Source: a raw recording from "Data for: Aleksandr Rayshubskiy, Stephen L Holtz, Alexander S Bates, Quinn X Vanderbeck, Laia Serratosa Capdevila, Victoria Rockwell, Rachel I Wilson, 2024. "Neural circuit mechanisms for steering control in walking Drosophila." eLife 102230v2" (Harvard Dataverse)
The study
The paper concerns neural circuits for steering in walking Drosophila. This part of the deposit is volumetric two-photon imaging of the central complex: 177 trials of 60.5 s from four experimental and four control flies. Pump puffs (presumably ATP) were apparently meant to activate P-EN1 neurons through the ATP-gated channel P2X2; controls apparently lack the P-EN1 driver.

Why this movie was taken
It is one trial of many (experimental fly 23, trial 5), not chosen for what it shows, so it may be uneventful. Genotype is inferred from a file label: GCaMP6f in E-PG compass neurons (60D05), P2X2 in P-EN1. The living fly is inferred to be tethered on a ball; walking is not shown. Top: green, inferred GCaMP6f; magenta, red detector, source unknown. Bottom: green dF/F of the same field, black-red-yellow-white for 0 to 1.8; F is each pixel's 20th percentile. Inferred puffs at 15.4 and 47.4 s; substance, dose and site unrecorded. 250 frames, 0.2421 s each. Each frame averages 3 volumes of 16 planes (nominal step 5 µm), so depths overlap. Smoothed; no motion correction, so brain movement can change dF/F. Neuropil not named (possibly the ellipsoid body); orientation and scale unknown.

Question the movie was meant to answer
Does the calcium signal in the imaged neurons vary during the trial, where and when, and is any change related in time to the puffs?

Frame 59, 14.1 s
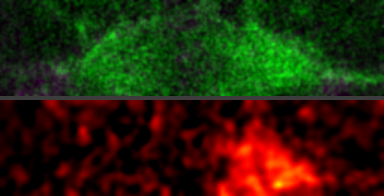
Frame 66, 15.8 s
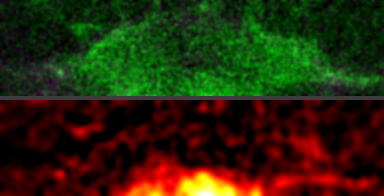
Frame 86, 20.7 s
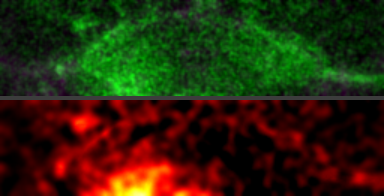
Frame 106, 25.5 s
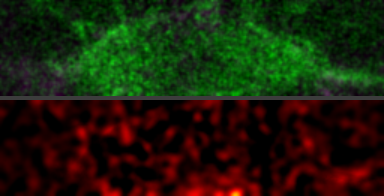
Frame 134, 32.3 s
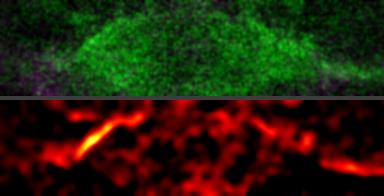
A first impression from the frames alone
Activity hands over from one flank to the same deep midline site within about 0.5 s of both inferred puffs. Seen: at 15.6-15.8 s and 47.6-47.9 s the flank calcium falls and a strong rise appears at the same deep midline site. The midline reaches this level at no other time. The preceding flank rise is much stronger the second time, yet the destination is the same. When the flank fades without a puff at 59.0-59.5 s, the midline stays moderate. Inference: puff-driven P-EN1 cells may push or reset E-PG activity to particular wedges. Two events, inferred puff times and no walking data leave natural turning possible.

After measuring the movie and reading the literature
Puffs send the compass signal to one spot
In this fly, both puffs (and 5 of 6 over two recordings) were followed by a burst of calcium at the same spot of the brain's compass, usually within about a third of a second, which is the repeatable 'bump jump' the source paper itself reports.

E-PG neurons form the fly's compass: a patch of calcium, the bump, marks heading on a ring. P-EN1 neurons normally rotate it during turns. Here they are thought to carry an ATP-gated channel, so a puff should move the compass without a turn. Walking is not in the movies and the puffed substance is not recorded, so cause cannot be tested directly; place and timing can.

The observation holds for 2 of 2 puffs in the main movie. The deep midline reaches dF/F 1.9 and 2.3, levels seen at no other time, about 0.3 s after each pulse, with patterns correlating at 0.95 and little in-plane motion. Two details need correcting: the flank had lost more than half its height before each puff, and its peaks were 1.18 and 1.50, not very different. The puff did not start the flank's decline. A small red rise at the same place (11-20%) is unexplained but far below the green.

Over both fly 23 trials, 5 of 6 puffs are followed by a deep-site onset within 1.3 s, 4 within 0.6 s, and 1 of 6 onsets is unpuffed. One strong response arose with the flank silent. None of 5 unpuffed flank fades led there, and unpuffed moments with similar patterns went elsewhere. In fly 19, 4 of 5 puffs led to one place. Two driver-less controls showed no fixed destination.

Results against this: one fly 23 puff gave nothing in view and one was late and weak; a simpler pattern-change test was not significant in either fly 23 trial; one of eight puffs in control fly 02 matched well by chance or otherwise. The field cuts the deep site, depths are summed, and the experimenter chose the moments, so the p values are approximate.

The source already states the result. Its Methods say the bump tended to jump to the same location in every trial and that puffs were timed by hand for large jumps. By inference, this explains both the fixed destination and the recurring flank state before the puffs. Figure 4's caption lists jumps after ATP, their rarity in controls, and an example.

The finding is real and correctly read, in two experimental flies by my count, and it is already in the paper. Whether the bump is shifted or rebuilt remains untested.

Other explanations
1. Natural turning coinciding with hand-timed puffs, about 0.05. For: flank fell before both main-movie puffs; no walking data; the puff timing was chosen by a watching experimenter, so random-shift p values are only approximate; 1 of 6 deep onsets was unpuffed. Against: 4 of 6 onsets within 0.6 s; one from a silent flank; 0 of 5 unpuffed fades did it.
2. Brain movement or focus shift, about 0.01. For: rim streaks elsewhere are motion; axial shift not measured; small red rise. Against: in-plane shifts small, compact patch, green rise ten times the red.
3. ATP without P-EN1 drive, dye bleed-through or pressure artefact, about 0.02. For: small red rise. Against: no fixed destination in 2 control movies; source controls and dye check. Controls are other flies in other views.
4. Same pre-puff state gives same destination without the puff. Against: matched unpuffed patterns did not go there, and the 45.2 s puff started from a different state. Few episodes (3-4 in the main movie).

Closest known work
Nearest: PMC12279373 (opened), the source. Same: jump after ATP, same location in every trial, hand timing, rare in controls. Differs: reports bump position over the ensemble, not this trial's images. Nothing substantial is left as new.
Green et al. 2019: cited by the source as method and earlier result; not read (the id tried from memory, PMC7688015, is not in the open collection).
PMC5440168 (opened at passages): P-EN activation with CsChrimson, E-PG responses in the gall; supports the connection, not local relocation of the bump in a walking fly.
PMC10881397 (opened at passages): ATP on P2X2 in the bridge, but in PFL2 cells with behavioural readout.

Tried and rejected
- Motion as cause: in-plane registration small at events; a 3-pixel test shift changed the estimate by 2.7 pixels. Axial motion untested.
- Simple pattern-change test: not significant in fly 23 (p 0.095, 0.23). With 2 and 4 puffs it is weak; kept as a negative.
- Similar pre-puff states as a circuit rule: rejected, since manual timing would produce them.
- Frames 244-250 as unpuffed control: weak and moving; replaced by 5 unpuffed flank fades in trial 12.
- Trial 24 as no-puff control: all dF/F below about 0.3, cannot test.
- Earlier statement that red shows no step: withdrawn; it rises 11-20%.

